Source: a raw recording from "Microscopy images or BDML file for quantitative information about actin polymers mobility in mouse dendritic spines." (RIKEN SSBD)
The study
The authors image cultured mouse hippocampal neurons before and after glutamate uncaging, a protocol for inducing structural long-term potentiation of spines, and ask how actin filaments affect the movement of large molecules inside spines. The collection covers different probes, mutants and shRNAs; each movie is one short example series.

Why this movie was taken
It is the control-shRNA example, the counterpart of a movie with ADF and cofilin knocked down. Dendrites and spines are shown by two-photon time-lapse. Grey is EGFP5, five EGFPs in tandem, a soluble probe filling the cytoplasm. It shows shape and is not a diffusion map. Single panel, 26.4 µm wide, 0.034 µm per pixel as shown (enlarged 3x). Six unevenly spaced frames at -20, -10, -1, +1, +15 and +30 min; uncaging at time 0 (inferred) falls between frames 3 and 4. The target spine is not marked and pulse settings are unknown. Frames are probably maximum projections, so depth is lost. Lightly smoothed, fixed contrast, gamma 0.7, no bleach correction; black edge strips are probably drift-correction padding.

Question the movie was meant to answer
In a control-shRNA neuron, do the shape, size or brightness of spines and dendrites change between the frames before and after uncaging, and if so, where and when?

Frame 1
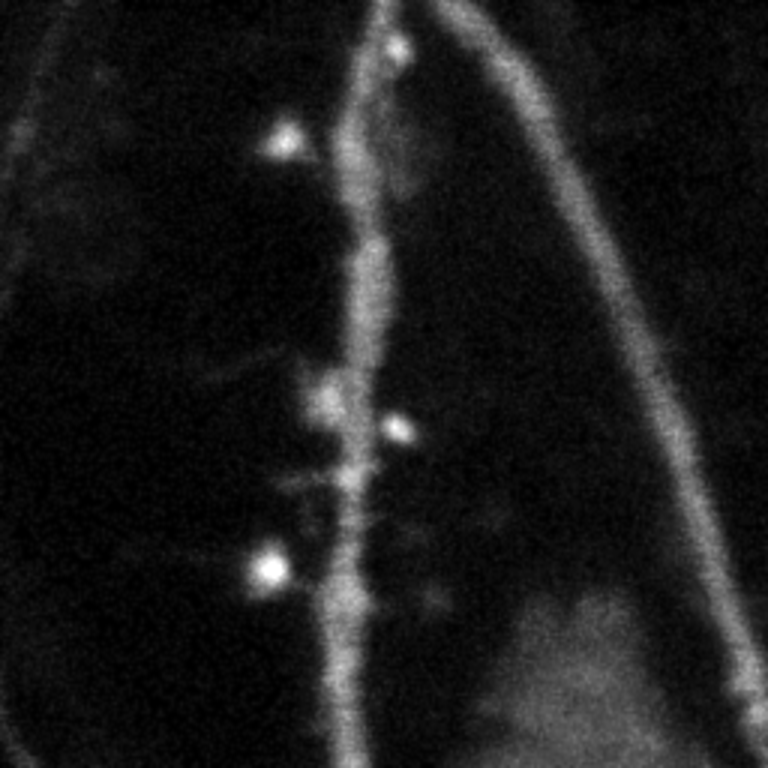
Spines on a hippocampal dendrite are small compartments, most of which receive one excitatory synapse. Each head is packed with branched actin that turns over within minutes, and in other work ADF/cofilin speeds this turnover by severing filaments. A thin neck slows exchange with the shaft. Glutamate uncaging at one head normally opens NMDA receptors, and calcium then drives actin remodelling and lasting enlargement, structural LTP. Here the control shRNA should leave ADF and cofilin intact, so this cell shows how the normal machinery responds.

At 20 minutes before the inferred stimulus, the central dendrite carries varied spines. Two rounded heads, roughly a micrometre across, stand off one side, the lower with a faint trace of neck. A smaller compact head lies opposite, near a broad protrusion close against the shaft, and a thin, headless process nearby is probably a filopodium. EGFP5 fills the heads more brightly than the shaft, perhaps because shaft organelles and microtubules exclude cytosol. The shaft is gently uneven but continuous, with no sign of injury beading. The neighbouring neurite is smooth and bears no obvious spines. The broad, dim mass beside it may be an out-of-focus cell body. This is one baseline time point, so spontaneous fluctuation is still unknown.

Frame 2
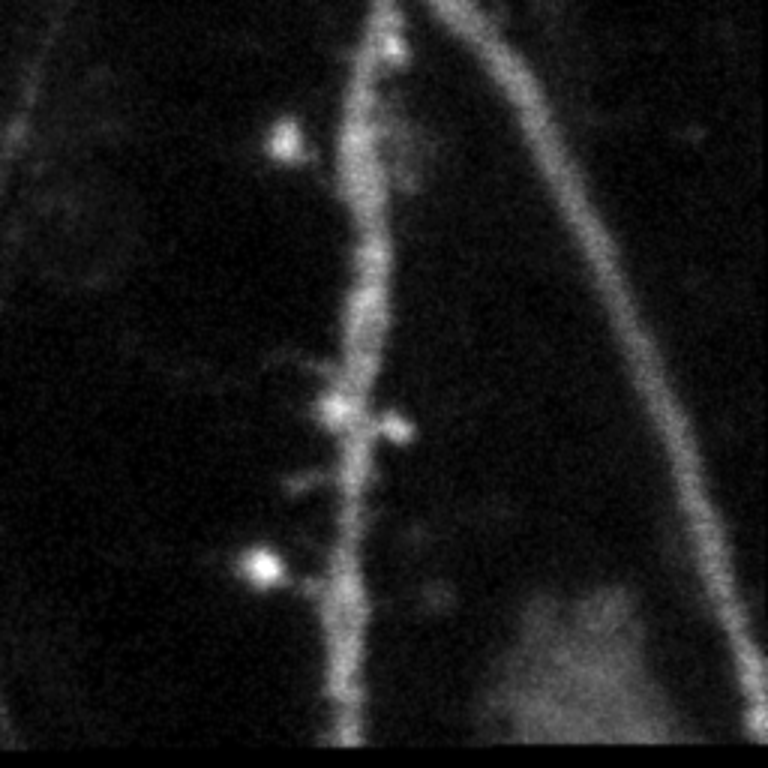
Before any stimulus, the spines are already reshaping, as expected where actin filaments keep polymerising and being cut. The broad protrusion beside the shaft has drawn into a more compact, brighter head, its core falling from about 1.9 to 1.1 µm². The small spine opposite now joins the shaft through a visible, short neck, while its head looks less bright and less sharply rounded; the neighbouring neurite also dims by about 15%, so part of that loss may be focus. The probable filopodium keeps nearly the same reach, about 2 µm, but looks thicker toward its tip. A faint process now meets the shaft just above the compacted protrusion. A faint thread already ran toward this place at -20 min, so a crossing neurite or a long, mobile filopodium is as likely as new outgrowth.

The two large heads persist with little net change in size. The lower one sits slightly farther from the shaft, with a clearer stub of neck at its base, while the upper one has lost a small pointed edge. Tilting or refocusing of spines could produce part of this, because projection hides depth. The shaft has shifted its gentle swellings but remains continuous. These changes set the spontaneous range that a later, stimulus-linked enlargement must exceed.

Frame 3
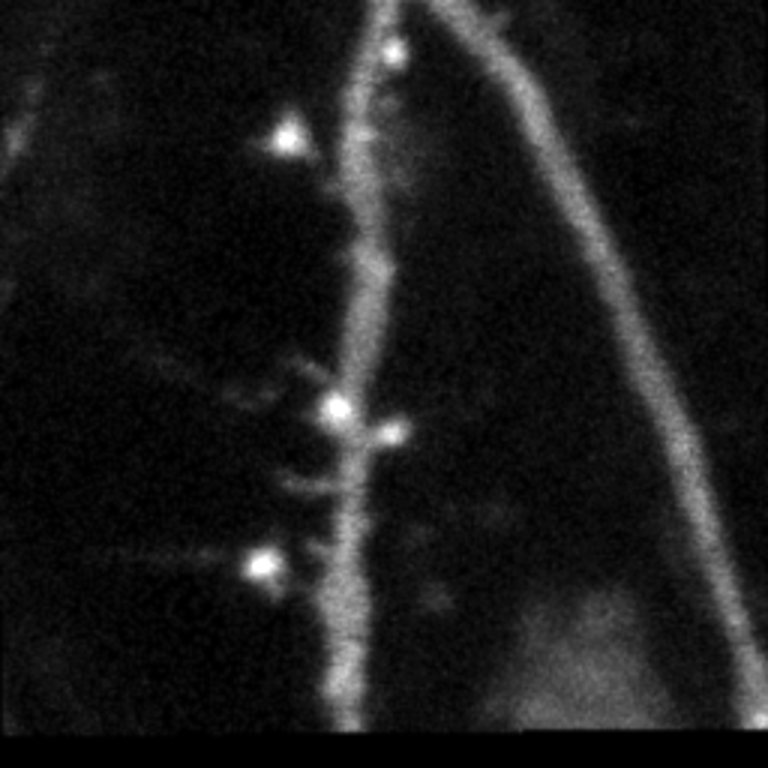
Just before the inferred uncaging, the spines still change shape modestly without a stimulus. The compacted head beside the shaft keeps its size but shines brighter, so its contraction seems to have finished. The small spine opposite holds its outline and its short neck. The probable filopodium is thinner and slightly curved at an unchanged reach of about 2 µm, so its actin core seems to bend or thin rather than clearly grow. A short stub now leaves the shaft just above the lower large head, and the process above the compact head angles away from the shaft, in line with a faint longer thread.

The upper large head has regained pointed corners, while the lower one keeps its size but has a small bulge on its shaft-facing side. A faint thread beyond the lower head is clearer; it could be a head filopodium or a passing axon.

The small head near the top also brightens, but the neighbouring neurite gains about a third in the same interval. Some stretches of the spiny shaft brighten while others dim, as a change in imaging depth could produce. The heads' brightening is therefore weak evidence that EGFP5 entered them, and a brighter head alone cannot identify the stimulated spine.

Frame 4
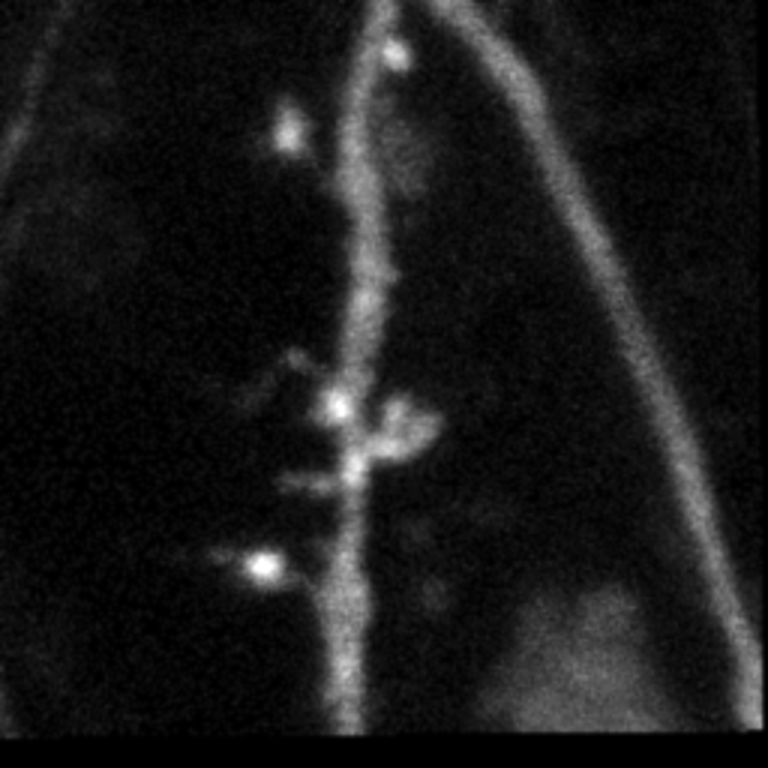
The small spine opposite the compact head has enlarged abruptly, making it the likely uncaging target. In two minutes its single head became a broad, lobed one, roughly twice as wide. Its outline tripled to about 3.3 µm² and its summed EGFP5 rose about 2.4-fold over baseline, far beyond its earlier fluctuations. Calcium entering through NMDA receptors probably triggered rapid actin branching that pushed the membrane outward, and the notch between lobes suggests uneven pushing. Filament severing by ADF/cofilin may help, but in the paired knockdown movie one small spine also spreads sideways at +1 min, so the early push need not depend on it.

EGFP5 has entered the new volume, but the head's peak brightness has not risen. The lobes may be thin in depth, or dense actin may exclude or slow this large probe; this frame cannot separate these. The shaft at the spine's base is also brighter.

Other heads do not enlarge. The compact head and the upper large head dim, as does the neighbouring neurite, by about a fifth, so much of that dimming is probably imaging depth. The target grew against this trend. The lower large head shows a thin neck and a brighter stub on its outer side, where the faint thread lay. The shaft remains unbeaded, so the response is local. One minute cannot show whether the growth lasts.

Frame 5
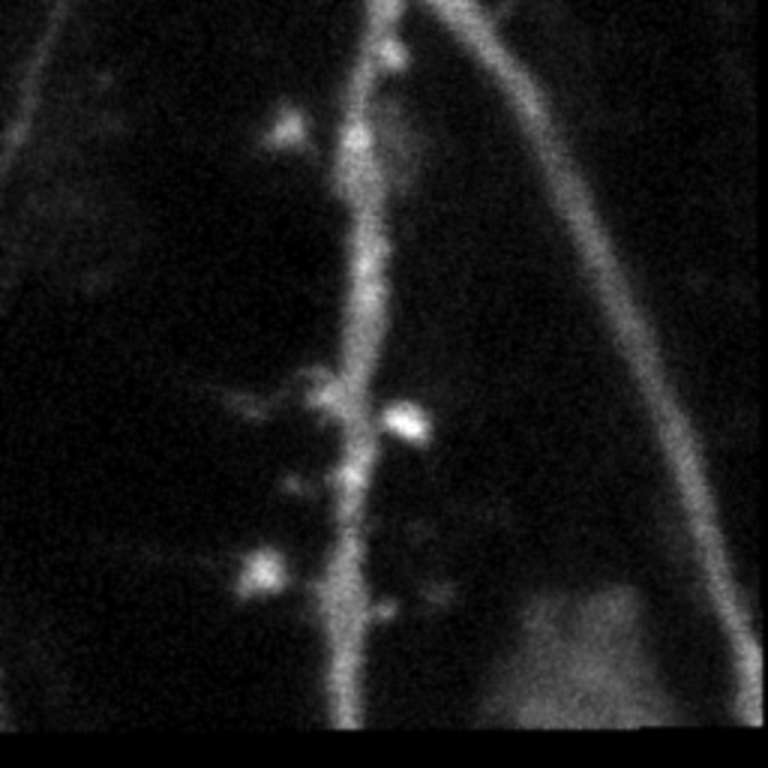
Fifteen minutes after the inferred stimulus, the likely target spine has consolidated its early spread. The notched, lobed head has rounded into one compact, brighter head. Its outline has fallen from about 3.3 to 2 µm² but remains about twice baseline. Its summed EGFP5 is also still about twice baseline, so the head appears to have packed most of its gained volume into a thicker shape; late entry of the probe is not needed to explain the brightness, though tilting could contribute. The actin that pushed out the lobes was probably reorganised into a more stable network while membrane tension rounded the head. In other uncaging work, cofilin retained at the base of the spine head forms a stable complex with filaments at this stage (PMC7688896), so stabilisation may matter more than continued severing. The broad link to the shaft has become a narrow, dim gap, consistent with a thin neck.

The compact head opposite loses its sharp core and spreads against the shaft again, much as at -20 min. The other heads dim, the lower large one becoming less regular, while the probable filopodium dims and thins but its tip keeps its reach. The neighbouring neurite dims by a similar fraction, so imaging depth probably explains much of this, and competition from the potentiated spine is not needed. The target alone brightens against the trend. A small new protrusion appears on the shaft about 6 µm from the target.

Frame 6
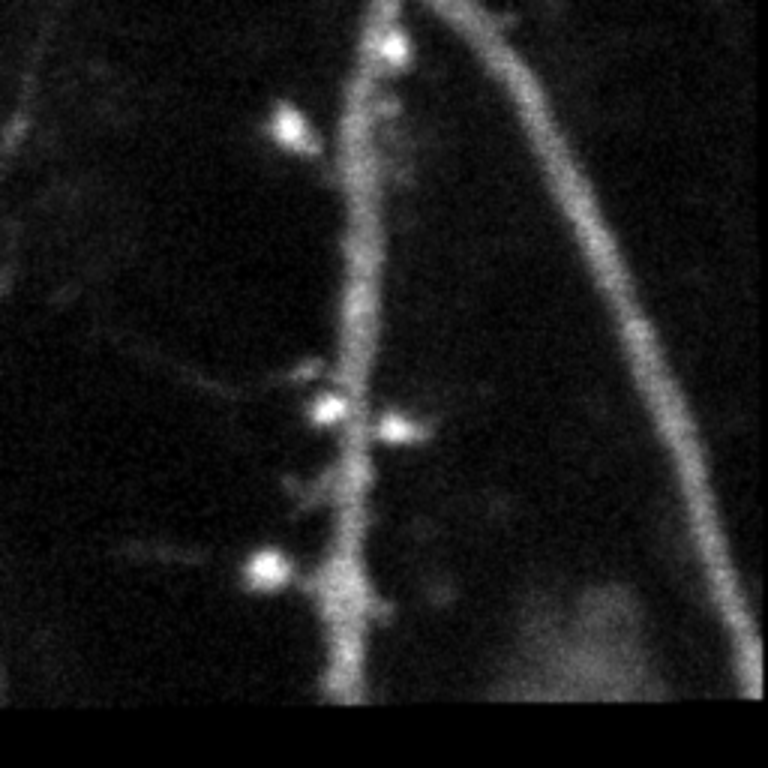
The likely target spine has given back much of its enlargement half an hour after the inferred uncaging and is still remodelling. Its bright core is smaller than at 15 minutes and lies closer to the shaft, while a dim, tapered extension reaches outward. Actin may be pushing out a thin lobe there as the main head contracts, although tilting could also redistribute the projected EGFP5. Its summed EGFP5 is still about 1.6 times baseline, but the neighbouring neurite and the other large heads are brighter too. Measured against them, the remaining gain is only about 1.2 to 1.3 times, close to the scatter among spines, so lasting enlargement is possible but not shown.

The other heads brighten as well. The compact head opposite separates from the shaft again, the lower large head becomes rounder, and the small head near the top gains almost as much over its baseline as the target does. The neighbouring neurite brightens by more than half since the previous frame, while the spiny shaft brightens in some stretches and dims in others. A change in imaging depth fits this better than spines refilling with EGFP5. The abrupt spread at one minute therefore remains the evidence for the target. The probable filopodium becomes thicker and perhaps forked without extending farther, and the new protrusion on the lower shaft persists as a blunter bump. The shaft stays continuous, without injury beading.

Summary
Dendritic spines hold synapses on a continually rebuilt actin network, so their shape reflects the balance of filament growth, severing and membrane tension. From -20 to -1 min, without a stimulus, a broad protrusion beside the shaft compacted into a round head, a probable filopodium changed thickness but hardly its reach, and the two large heads changed outline with little change in size.

By +1 min, one small spine opposite the compacted head had spread into a broad, notched head, with about three times the outline and 2.4 times the summed EGFP5. It is the likely uncaging target. NMDA receptor calcium entry probably drove rapid actin assembly, perhaps helped by ADF/cofilin, but neither calcium nor actin was imaged. By +15 min this head had rounded into a brighter, probably thicker one that kept about twice its baseline EGFP5. By +30 min its core had shrunk toward baseline size, with a dim extension outward. Other heads dimmed and brightened largely together with the neighbouring neurite, so much of that change is probably imaging depth. The shaft stayed continuous and unbeaded.

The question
Yes, partly answered. One spine enlarges abruptly between -1 and +1 min, beyond its own baseline changes, and no other spine spreads this way. It is compact, bright and about twice its baseline outline at +15 min, while other heads and the neighbouring neurite dim. At +30 min persistence is uncertain: its signal is about 1.6 times baseline, but only 1.2 to 1.3 times once compared with the neurite and other heads, and one untargeted head gains almost as much. The dendrite shaft shows no lasting change. Other uncaging work finds a rapid transient phase followed by a smaller plateau (PMC6763442), and cofilin knockdown blocks long-term enlargement (PMC5011767). In the paired knockdown movie one small spine also spreads at +1 min, about doubling its signal, and is back at baseline signal by +30 min. One inferred target in each movie cannot establish lasting potentiation or a role for ADF/cofilin.

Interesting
1. The likely target expands as lobes, then rounds by +15 min. Actin may push at separate membrane sites before contraction or tension merges them. The shape change is clear, the mechanism a guess. Fast imaging of labelled actin with super-resolved membrane, with and without Arp2/3 or myosin II inhibitors, would test it.

2. The target's summed EGFP5 is highest at +1 min, but its peak brightness rises only as the head rounds by +15 min. This suggests that volume gained as thin lobes is later packed into a thicker head; exclusion of the large probe by dense actin is not ruled out. The order is moderately certain, though display clipping hides the full size of the peak rise. Co-imaging a small dye and a membrane marker, with photobleaching or photoactivation of EGFP5, would separate thickness from exclusion.

3. A small protrusion appears on the lower shaft by +15 min and remains at +30 min, about 6 µm from the target. It may be a new spine precursor or routine turnover; a stimulus link is weakly supported. Repeated volumetric imaging against mock uncaging, followed by synaptic staining, would test it.

